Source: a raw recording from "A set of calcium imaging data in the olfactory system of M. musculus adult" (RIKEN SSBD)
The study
Two-photon calcium imaging in living adult mice of sensory neurons, their axon terminals in olfactory bulb glomeruli, and mitral/tufted cells, comparing activity during nasal airflow (natural breathing, artificial sniffing or continuous flow) and during odors at several dilutions.

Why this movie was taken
It is one of a series of short scans of the dorsal bulb of an anesthetized mouse, recording mitral/tufted cell dendrites in glomeruli with GCaMP3 (brighter when calcium rises). No odor is listed; sniff times and airflow condition are unknown. Both panels show the same 509 x 56 µm strip, 0.66 µm per displayed pixel (enlarged 3x). Top: fluorescence in gray, lightly smoothed. Bottom: dF/F against the mean of the whole movie, after 5 µm blur: black no change, red +12%, yellow +32%, white +60% or more, blue -10%, cyan -20%. So colors show departures from the movie's average, not from a resting baseline. Detector offset was not subtracted, and motion and bleaching were not corrected; color in dim areas may be largely noise. 120 frames, 0.061 s apart, 0.0 to 7.3 s. No glomerulus is labeled.

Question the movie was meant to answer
Without a listed odor, does calcium in mitral/tufted cell dendrites change over time, and if so where in the strip and with what timing?

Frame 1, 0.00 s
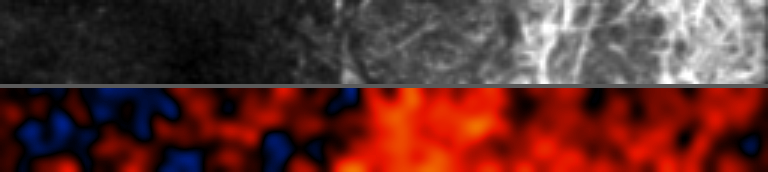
Mitral and tufted cells, the output neurons of the olfactory bulb, send apical dendrites into glomeruli, where they branch into tufts. There they receive glutamate from sensory axons that share one odorant receptor, while periglomerular and short-axon cells adjust that drive. Calcium enters active tufts through glutamate receptors and voltage-gated channels, and GCaMP3 brightens, decaying over a few hundred milliseconds, so it smooths fast spiking. In other work, airflow alone can activate sensory neurons, partly through their mechanosensitivity, and breathing paces the bulb even without odor [PMC7378796]. With no odor listed, this scan asks whether tufts change activity anyway, and whether each glomerulus does so on its own.

The labelled dendrites form a moderately bright tangle of fine branches beside a much brighter region with thick processes; dark round gaps there are probably unlabelled juxtaglomerular cell bodies or vessels. The fine tangle holds raised calcium, about 12% above its movie average and 7-17% across most of it, and the rise weakens near the tangle's edges, as expected if one glomerulus shares a common input. The brighter dendrites sit about 6-8% up, however, so the tangle's own excess is small, and early bleaching could add to both. The sparsely labelled end shows patchy noise. One frame cannot tell whether the tangle's calcium is rising, falling or sustained.

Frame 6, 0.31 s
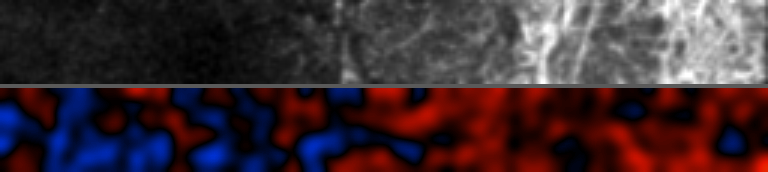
Calcium in the fine dendritic tangle is falling, so the scan probably caught the tail of an activation that began before recording. The tuft averages about 12% above its movie average for the first 0.06 s, about 10% through 0.12-0.18 s, and 4-6% by 0.25-0.31 s, with some patches slightly below. That pace fits GCaMP3 signal decaying as calcium is pumped out and buffered after mitral/tufted firing or glutamate input wanes. The drive may have been one sniff or a spontaneous burst; without airflow timing, I can't say which.

The neighbouring thick dendrites do something similar: they rise to about 11% at 0.06 s and drop to about 2-4% by 0.25-0.31 s. The sparsely labelled end rises to about 7% at 0.12 s and is back at or just below average by 0.31 s. The tangle exceeds its neighbours by only a few percent at first, and by 0.31 s that excess is almost gone, so this decay alone does not show a separate input. Part of it is probably shared, through bleaching, the start of the scan, or one activity cycle common to several glomeruli.

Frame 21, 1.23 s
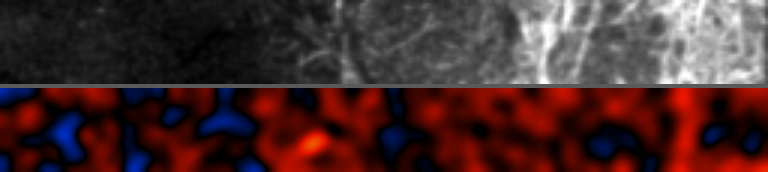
The tuft in the fine tangle passes through a calcium trough and begins to refill. It slips below its movie average by 0.49 s, is lowest around 0.92-0.98 s at about 6% down, with patches near 10%, and is about 4% above average by 1.17-1.23 s. The trough probably reflects weak glutamate drive, perhaps with periglomerular inhibition, or simply rest between two activations.

The thick dendrites and brightest mesh don't follow. They rebound to about 7-9% up at 0.43 s, when the tangle is nearly at average, and rise again at 0.74-0.86 s and 1.17-1.23 s, with falls to about average near 0.61 and 0.98 s. These rises, about 0.37-0.4 s apart, suggest breathing-paced calcium entry: mice under anesthesia usually breathe at 2-4 Hz, and most glomeruli receive sensory input locked to it [PMC7378796]. In-plane shifts are only about 0.1-0.2 µm, so sideways movement is a weaker explanation. The tangle, staying low through two cycles, apparently has a different input.

From about 0.98 s a small branched process on the sparse side also brightens, reaching about 15-20% in patches by 1.23 s. It leads the tangle slightly and ignores the beat, so local calcium entry is plausible.

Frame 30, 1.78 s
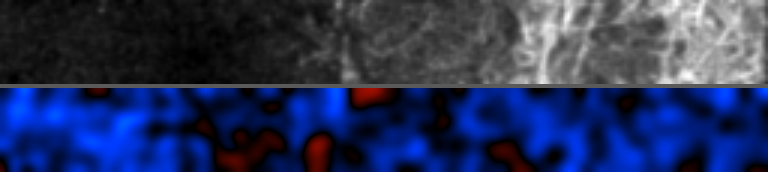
The fine tangle's tuft completes a second, weaker calcium rise: it holds roughly 3-7% above its movie average from 1.29 to 1.66 s, against about 12% at the start. The thick dendrites fall to average at 1.35-1.47 s while the tuft stays up, so the rise favours a local input to the tangle, probably another small bout of glutamate drive.

The small branched process beside the tangle is raised too, peaking at 1.29-1.35 s and staying up, with patches of about 15-20%, to 1.47 s before fading by 1.78 s. The rise that began near 1.0 s therefore lasts about 0.7 s. Its branches stand out more while bright, as calcium entry itself would make them do, and the neighbouring dendrites do not lose or gain sharpness, so real calcium entry is likelier than a focus shift.

The thick dendrites rise at 1.29 and 1.53-1.59 s and dip near 1.41 and 1.78 s, continuing the beat of about 0.37 s; the far sparse end dips with them. At 1.78 s the tangle falls as well, to about 3% below average, so the end of its bout merges with the beat's trough. Two tuft rises this unequal don't establish a slower rhythm.

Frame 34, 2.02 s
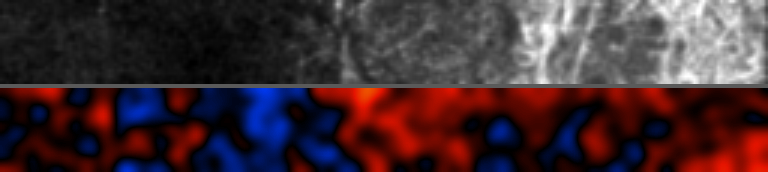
The fine tangle's tuft is raised again, riding on the upstroke of the beat but outlasting it. The thick dendrites and brightest mesh leave their trough first: they are about 3-4% above average by 1.90 s, while the tangle is still slightly low, and peak near 1.96 s at about 4-7%. The dim, sparse end recovers at about the same time, from 5% below average at 1.84 s to slightly above. Several groups of dendrites thus rise together, as expected if breathing-paced sensory drive reaches them all, though small movement in depth cannot be excluded.

The tangle follows, from about 1% below average at 1.90 s to 4% above at 1.96 s and about 5% at 2.02 s, slightly more near its border with the sparse side. By 2.02 s the thick dendrites are already falling. That lag, and the tangle's continued rise, suggest local glutamate drive added to the shared beat, though two frames are thin evidence. It may continue the second bout rather than start a third. The small branched process does not brighten with the tangle and is about 3% below average at 2.02 s, so the two probably do not share this input.

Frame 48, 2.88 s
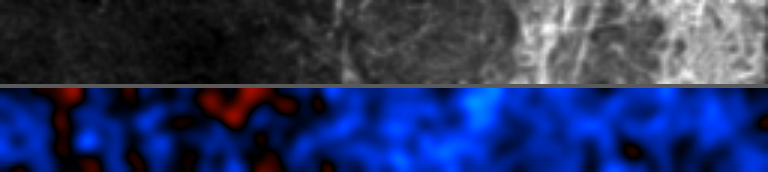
The fine tangle's tuft loses its calcium again and settles into a second trough. A raised core persists at 2.15 s, while its edges and much of the thick-dendrite region have already dropped. By 2.33 s the tangle is about 4% below average, and it sinks to about 6% by 2.70-2.82 s, with patches near 10%.

The thick dendrites and brightest mesh keep cycling meanwhile, peaking near 2.33 and 2.64 s at about 2-6% above average and dipping near 2.15, 2.52 and 2.88 s. Through two of their peaks the tangle stays low. This lasting, bounded deficit is stronger evidence than the brief swings that the tangle follows its own input, probably withdrawn glutamate drive with or without periglomerular inhibition.

At 2.88 s most of the strip falls together in another trough of the beat, and the tangle's drop to about 8% probably includes a small share of it.

The tangle's two troughs begin about 1.8 s apart, roughly five times the beat. If that beat is breathing, whose usual rate under anesthesia is 2-4 Hz [PMC7378796], this tuft is not activated by every breath; its slower changes may come from its own glomerular network or from fluctuating sensory drive.

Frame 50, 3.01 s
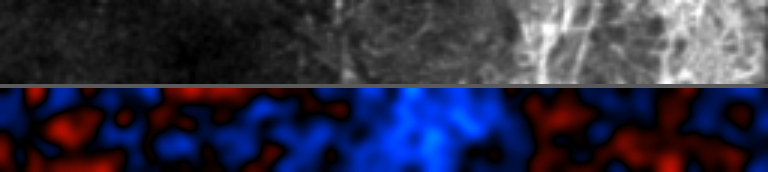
The fine tangle's tuft stays in its calcium trough while its surroundings recover, so the deficit belongs to this tuft and not to the whole strip. The thick dendrites climb from about 6% below average at 2.88 s to 3% below at 2.94 s and just above average by 3.01 s, and the dim, sparse end returns to average with them. This is the next upstroke of the beat of about 0.37 s. It raises dendrites of different brightness over broad areas, more as shared rhythmic drive would than as a sideways shift of edges, although movement in depth could still contribute.

The tangle's core remains about 7-8% down throughout, with patches 11-12% down, and the deficit ends close to the border with the thick dendrites. Since the tangle does not rebound with its neighbours, most of its deepening at 2.88 s was its own loss of calcium. Weak glutamate drive remains the likely cause, possibly with periglomerular inhibition, which this scan cannot separate. The low state has now lasted about 0.7-0.8 s, similar to the first trough, with no clear refilling yet.

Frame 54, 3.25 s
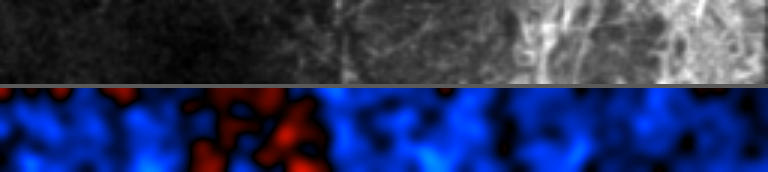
The fine tangle's tuft remains in its second calcium trough, now about 0.9-1 s long and longer than the first. It eases from about 7% below average to 5% at 3.13 s, then slips back to 7% by 3.25 s, so there is no sustained refilling yet. Glutamate drive to this tuft probably remains weak.

The thick dendrites and brightest mesh pass through one more cycle of their beat: about 2-4% above average at 3.07 s, near average at 3.13 s, and 4-6% below by 3.25 s, when the far sparse end falls with them. The trough comes about 0.37 s after the one at 2.88 s, as before. Regular repetition suggests breathing-paced calcium entry in both, with movement in depth the main alternative. The tangle changes by only about 2% while its neighbours swing by about 8%, so it joins this beat weakly at most.

The dim tissue bordering the tangle, including part of the small branched process, is raised patchily, averaging only 1-3%. It does not fall with the thick dendrites or the far end, so it too lies outside the beat, though noise alone could make such small patches.

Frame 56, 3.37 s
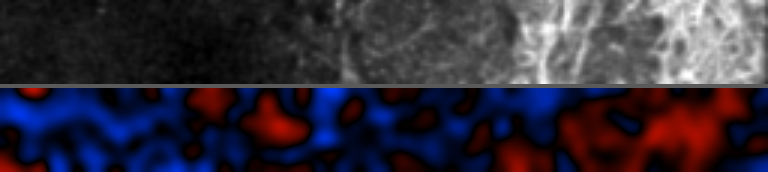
The fine tangle's tuft comes out of its second trough, probably because its calcium is refilling as the beat turns upward. It is still about 6% below its movie average at 3.31 s, then only about 1% below at 3.37 s, a gain of 5% in one step. The brightest mesh and the dim zone among the thick processes recover first, to just below average at 3.31 s and 2-3% above at 3.37 s; the thick processes reach average only at 3.37 s. The far sparse end recovers later, still about 3% down. The upstroke therefore passes through these areas with slightly different timing, which fits separate groups of dendrites sharing a rhythmic drive better than the whole strip shifting at once.

At the earlier rebound around 3.01 s the tangle stayed about 7% down; now it nearly reaches average while its neighbours are similarly raised. That difference points to added local drive, perhaps returning glutamate or easing inhibition. Still, only one frame shows the recovery, and the tangle is not yet clearly above average, so a third activation is unproven.

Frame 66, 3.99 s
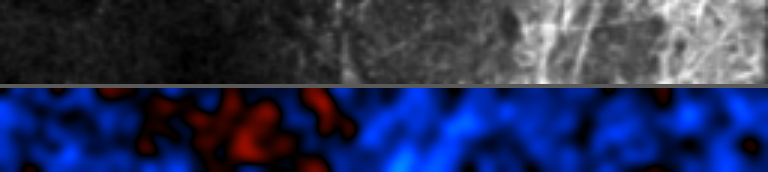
The fine tangle's tuft refills only weakly, then loses calcium again, so the third activation suspected at 3.37 s never clearly develops. It reaches about 2-3% above its movie average at 3.44-3.50 s, together with the peak of the beat in the thick dendrites, and by 3.56 s the excess is gone. The tuft then stays just below average through 3.74 s while the thick dendrites pass their trough near 3.62 s, so a small recovery is plausible.

The clearer local event follows: at 3.80-3.86 s the tangle sinks from 2% to 4% below average while tissue on both sides is 2-4% up at the next beat peak, and at 3.93 s it is 5% down. This glomerulus probably loses its own glutamate drive, perhaps with added inhibition. By 3.99 s the thick dendrites and the far end fall too, on schedule with their beat, and the tangle reaches about 7% down, with patches near 10%.

The tangle's low states start at uneven intervals and its rises keep shrinking, so it shows no regular rhythm of its own, unlike the steady beat of about 0.37 s beside it.

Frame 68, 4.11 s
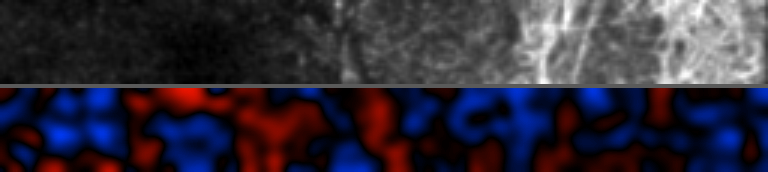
The fine tangle's tuft stays in its third low state at 4.05 s, then returns to its movie average by 4.11 s. Its mean rises by about 7% in that single 0.06 s step, more than the 3-4% by which the thick dendrites and brightest mesh climb out of their trough, so calcium is probably re-entering as glutamate drive resumes on top of the shared beat. At 4.05 s the tuft is still about 7% down, with patches near 11%, while the thick dendrites are 4-5% down, so part of its deficit remains local.

The tuft's abrupt recoveries here and at 3.37 s both begin as its neighbours' beat turns upward. A breath may therefore help to trigger refilling without doing so every time, though two cases are few and some shared signal could come from out-of-focus tissue.

Within the tuft, a band near the sparse side is raised while the rest is mixed or slightly low. This could be the start of patchy refilling, but one frame cannot separate it from noise. If the recovery holds, this low state lasted only about 0.3 s, shorter than the earlier two, again arguing against a regular slow rhythm.

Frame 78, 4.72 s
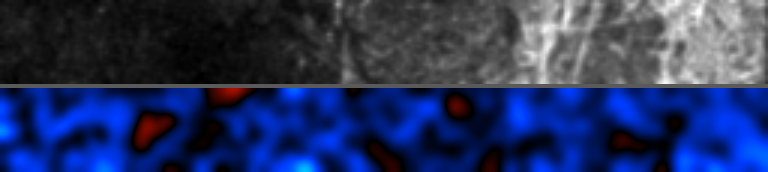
The fine tangle's tuft keeps the recovery seen at 4.11 s only briefly, then shows a small third calcium rise. It is about 2% above its movie average at 4.17 s, dips to 3-4% below at 4.36-4.42 s together with the thick dendrites and far end, then recovers to about 4% up at 4.54 s, with patches near 8%, and weakens after 4.60 s. Returning glutamate drive is the likely cause, but the rise is far smaller than the opening activation.

It isn't confined to this tuft: the dimmer zone between the thick processes and the brightest mesh rises by the same amount at 4.54 s, while the thick processes only reach average and the sparse border stays low. This peak falls on the regular beat, so rhythmic drive shared by several glomeruli could explain much of it.

By 4.72 s nearly the whole strip is lower, about 6% in the thick dendrites and mesh and 3% in the tuft. This is the next trough of the beat, 0.37-0.4 s after the last, and it overlaps any decay of the tuft's own calcium.

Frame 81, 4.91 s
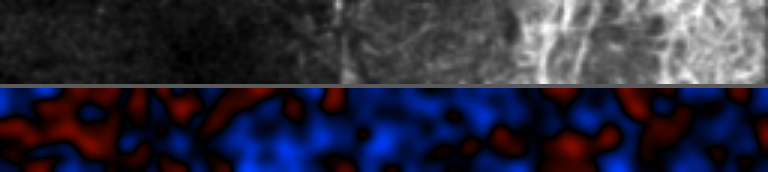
The fine tangle's tuft shows no further rise after its small third one; it stays about 2-3% below its movie average through 4.91 s while its neighbours complete an upstroke. At 4.78 s the thick dendrites and brightest mesh are about 7% down, in the trough of their beat, and the far sparse end about 5% down. By 4.91 s they have climbed to about average, with the far end slightly above. The tuft, which dipped less, does not climb at all. A fading glutamate drive would explain why it gains nothing from this cycle.

The neighbours' rebound over about 0.13 s follows the same timing as the earlier ones, so it is probably breathing-paced calcium entry again, with movement in depth still possible. The far sparse end joins although it is separated from the bright dendrites by the tuft and by tissue that hardly cycles, which suggests at least two groups of dendrites locked to the same rhythm.

The dimmer zone among the thick processes recovers with them and not with the tuft, which weakens the idea that those two share an input. The tuft's change is barely larger than the flicker, so a fourth low state isn't established.

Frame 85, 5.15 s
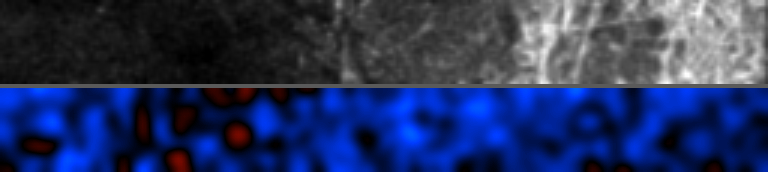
The fine tangle's tuft has entered a modest fourth low state, probably because its glutamate drive stays weak. It sinks from about 3% to 6% below its movie average between 4.91 and 5.15 s. At 4.97 s the thick dendrites are about 1% up and the far sparse end about 3% up, at the peak of their beat, while the tuft is 4% down, so part of its deficit is not shared by the whole strip. That strengthens the fourth low state I called unestablished at 4.91 s.

The deficit stops near the thick dendrites but spills past the tangle into the dim tissue beside the branched process, which is about 3-4% down and also fails to follow the beat. Diffuse out-of-focus signal may contribute, so it isn't cleanly one glomerulus.

The thick dendrites then drop to about 4-5% below average by 5.09-5.15 s, and the far sparse end follows one frame later. This trough comes 0.3-0.4 s after the last, so it is another cycle of the beat. Calcium in several glomeruli paced together by breathing is the likelier reading than a focus change, since their fine structure does not blur with it.

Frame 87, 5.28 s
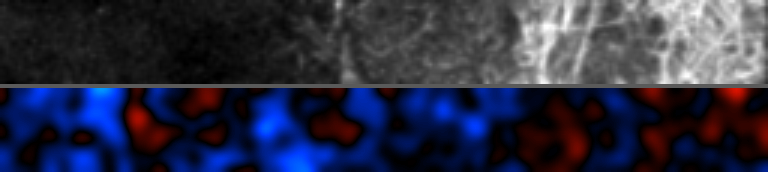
The fine tangle's tuft holds its fourth low state for one more step and then eases. At 5.21 s it is about 7% below its movie average across most of its width, with patches near 10%, while the thick dendrites have partly recovered to 3% below, so the deficit is again concentrated in this tuft, consistent with glutamate drive staying weak. By 5.28 s the tuft is only about 3% down, with patches still about 6% low. Calcium may be starting to refill, but the thick dendrites and brightest mesh rise by a similar 4%, to just above average, in the same 0.06 s, so much of the step is probably the shared upstroke of the beat.

The far sparse end is still about 5% down at 5.21 s and 3% down at 5.28 s, recovering later than the bright dendrites, as it did at 3.37 s. A delay suits separate dendrites receiving the same rhythm at slightly different times; it is harder to explain by the field moving as one piece.

A small patch beside the branched process is also up about 5%, no larger than the flicker. No new activation is established.

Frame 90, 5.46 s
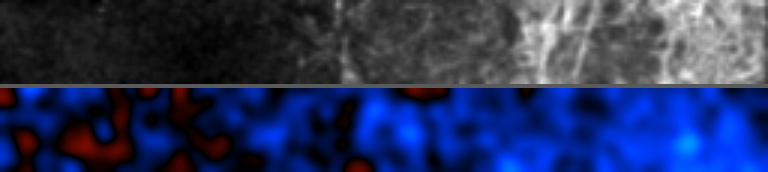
The fine tangle's tuft doesn't continue the refilling hinted at 5.28 s. It is about 2% below its movie average at 5.34 s, 4% at 5.40 s and 5% at 5.46 s. Weak glutamate drive may persist, but nothing here is specific to this tuft: the thick dendrites fall with it over about 0.12 s, to 6% below average, and the brightest mesh falls furthest, to about 9%. This is the next trough of the beat, and the tuft may carry a weak version of it. The mesh stays as sharp as before, so loss of focus does not explain the drop. The far sparse end stays near average and hardly shares this dip, so its cycle differs here, though that dim tissue is noisy.

The dips at about 4.36, 4.78, 5.09 and now 5.46 s continue a beat of about 0.37 s, or 2.7 cycles per second, present since the first second. That lies inside the 2-4 Hz breathing range of anesthetized rodents, in which most glomeruli receive breath-locked sensory input [PMC7378796]. Breath-locked calcium entry is therefore likely, with some movement of the bulb possible; without an airflow trace I can't measure each share.

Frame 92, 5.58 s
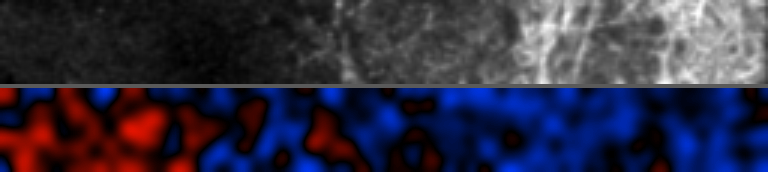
The fine tangle's tuft stays in a low calcium state, easing only partly as the beat's trough lifts, so nothing here shows glutamate drive returning by itself. At 5.52 s the tuft is about 5% below its movie average, but the thick dendrites and brightest mesh are lower still, at 7-8%, so the deficit is no longer specific to one glomerulus. By 5.58 s the mesh has recovered most, to about 3% below, the thick dendrites remain about 4% down, and the tuft is patchy at about 2% down, with spots near average toward the sparse side. Dendrites on both sides of the border thus rise together, as in earlier upstrokes.

The small branched process holds a patch about 5-8% up in both frames. Weak local calcium entry is possible, as is noise.

The far sparse end rises from just below average to about 3% above by 5.58 s, with patches near 10%. The rise covers most of that end and stops before the dim tissue beside the branched process, unlike random noise. Because few labelled branches are resolved there, the signal may come from out-of-focus dendrites of another glomerulus that shares the beat.

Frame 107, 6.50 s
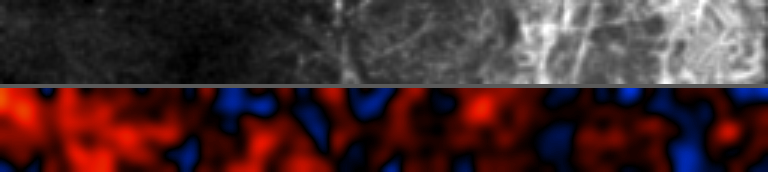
The far sparse end now shows the largest calcium changes of this interval, while the fine tangle's tuft stays near or below average until a possible new rise. The far end climbs to about 8% above its movie average at 5.71 s, 4% at 6.01-6.07 s and 8% again at 6.44 s, with falls between. These peaks follow the beat of about 0.37 s but are stronger than before and end sharply before the branched process. Probably an out-of-focus glomerulus there is responding more strongly to successive breaths, though few labelled branches are resolved.

The thick dendrites beat less strongly, dipping near 5.83-5.89 and 6.20-6.26 s and peaking about 4% up at 6.01 s. At 5.71 s they are still slightly low while the far end peaks, so the two do not simply share one brightness change.

The tuft is about 2% up at 5.64-5.71 s, 3-4% down from 6.07 to 6.38 s, and lowest toward the sparse side. By 6.50 s it is about 2% up, with patches near 6%, whereas the thick dendrites gain nothing further. Returning glutamate drive could explain this local rise, but one raised frame isn't an established activation.

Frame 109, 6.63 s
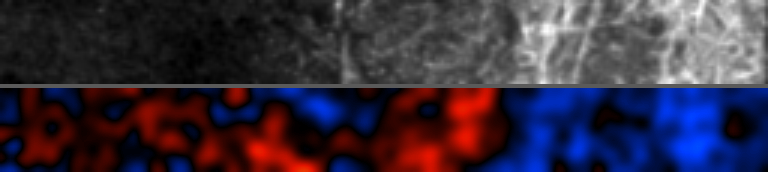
The fine tangle's tuft sustains and slightly strengthens the calcium rise that began at 6.50 s, making a local activation much more convincing. At 6.56 s it averages about 3% above its movie average while the thick dendrites and brightest mesh fall to 4% below. By 6.63 s it averages 4%, with its side nearest the thick dendrites reaching about 10%, while those neighbours are 5-6% below; the change of sign falls at the tangle's edge. The neighbours are in the trough of their beat, about 0.37 s after the last one near 6.26 s, and the tuft rises against it. Returning glutamate drive to this glomerulus is the likeliest cause. The rise is still smaller than the opening activation.

The rise is strongest on one side of the tuft, so some of its dendrites may be recruited before others, or input may simply arrive unevenly. Dim tissue beside the branched process is also patchily raised, so the signal isn't cleanly confined to one tuft. The far sparse end falls from its strong peak at 6.44-6.50 s to about 2% above average, again along with the beat.

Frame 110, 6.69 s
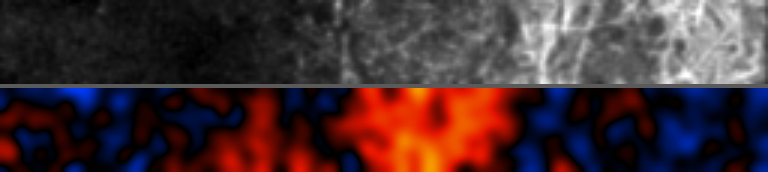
The fine tangle's tuft now undergoes a clear activation. Calcium rises across nearly its whole width in one 0.06 s step, from an average of about 4% above its movie average to about 13%, with most of the tuft at 7-19%. The thick dendrites and brightest mesh only recover from 5-6% below average to 1-2% below as their beat turns upward, so a shared upstroke could supply a few percent but not this bounded rise. Its edges match the tangle, supporting a burst of glutamate drive to one glomerulus.

The step starts just as the neighbours leave their trough, so a breath may have helped to trigger it, though most earlier breaths drew no such response.

The rise began patchily at 6.50 s and now fills the tuft. In other work, mitral cells of one glomerulus excite each other through gap junctions and released glutamate, which could help recruit the tuft together; this scan can't test that.

This already matches the level of the first frame, so the shrinking trend I described at 3.99 s doesn't hold. The dim sparse-side tissue rises only patchily, perhaps from diffuse light or noise. The trigger, a sniff or spontaneous activity, remains unknown.

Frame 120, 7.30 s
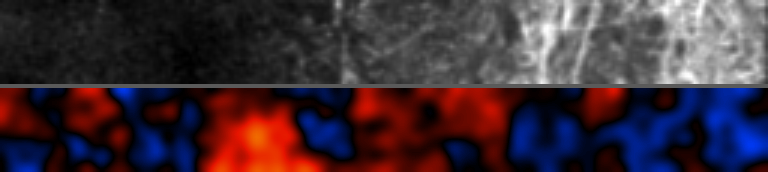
The fine tangle's tuft completes a full activation, the strongest of the recording. Calcium climbs to about 19-22% above its movie average at 6.87-6.99 s, with patches near 29% at the 6.93 s peak, then falls to about 9% by 7.18 s and 4% by 7.30 s. That is nearly twice the opening level, although the opening event's peak was missed. At 6.99 s the tuft is near its maximum while tissue on both sides is in the trough of its beat, and the rise ends sharply at the tangle's edges, so movement can't explain it. A burst of glutamate drive to one glomerulus probably built over about 0.4-0.5 s and then waned over a little under 0.4 s.

The activation spans two cycles of the neighbours' beat, which peaks near 6.81 and 7.18 s, so it isn't a simple response to each probable breath.

From 7.24 s, dim sparse-side tissue next to the branched process also rises, averaging about 12% by 7.30 s in its stronger part, twice any earlier value there. It rises while the thick dendrites fall, so it is not the beat. Its breadth suggests a second glomerulus with few labelled dendrites, but two frames are too few to exclude noise, and the recording ends there.

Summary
Mitral and tufted cells receive sensory glutamate through dendritic tufts in glomeruli, where local interneurons adjust that drive; GCaMP3 reports the resulting calcium entry with a lag. Two kinds of change appear. The thick dendrites, the brightest mesh and the far sparse end rise and fall with a beat of about 0.37 s (2.7 Hz) from start to finish, by a few percent. One finely branched tuft joins this beat only weakly and follows slower, irregular bouts. It begins about 12% above its movie average and decays by about 0.4 s, partly along with its neighbours. It then sits low (about 0.5-1.1 s), rises weakly (1.2-1.7 and 2.0-2.1 s), and is mostly low from 2.2 to 3.3 s. Small fluctuations follow, including low states near 3.8-4.05 and 4.9-5.5 s. A full activation starts patchily at 6.50 s, fills the tuft by 6.69 s, peaks at about 22% at 6.93 s and fades to 4% by 7.30 s. Because the average includes the activations, the low states may simply be rest, so they are not evidence of inhibition.

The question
Yes, calcium changes without a listed odor, in two places and with two timings. The tuft's clearest event is from 6.50 to 7.30 s: it rises over about 0.4-0.5 s and falls over a little under 0.4 s, with sharp edges, while its neighbours dip at 6.99 s. Its other rises are weaker and irregular. On both sides of it, but hardly in the dim tissue beside the branched process, the beat repeats through 19 dips, with the far sparse end about 0.03 s later than the bright dendrites. Its rate fits breathing under anesthesia, usually 2-4 Hz in rodents, and most glomeruli receive breath-locked input without odor [PMC7378796]. In-plane shifts stay within about 0.25 µm in the bright dendrites and sharpness does not follow the beat, so calcium is likelier than movement, although movement in depth is not excluded. Without an airflow trace the link to breathing is inferred.

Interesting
First, neighbouring areas differ in how strongly they follow the beat. In two other scans of this series a 2.8-2.9 Hz beat is likewise confined to sharply bounded areas, some with different timing. Glomeruli may differ in airflow sensitivity, delay or local inhibition. My confidence that the pattern is real is fairly high; that it is breathing, moderate. Recording airflow, blocking the nostril and imaging the sensory axon terminals would test it.

Second, the tuft's abrupt rises often begin as its neighbours' beat turns upward, yet most beats bring none. A breath may trigger a burst only when the glomerulus's own network is ready, or the tuft may simply pick up some shared light. My confidence is low. Longer scans with measured breaths, and with glutamate receptors or gap junctions blocked, would help.

Third, sparse-side dendrites show events of their own: the branched process brightens at about 1.0-1.7 s, and the dim tissue next to it reaches about 12% at 7.24-7.30 s. Either could be a sparsely labelled glomerulus or a single cell. My confidence is moderate for the first and low for the second. Repeated, motion-corrected scans with a second, calcium-insensitive label would show whether they recur.

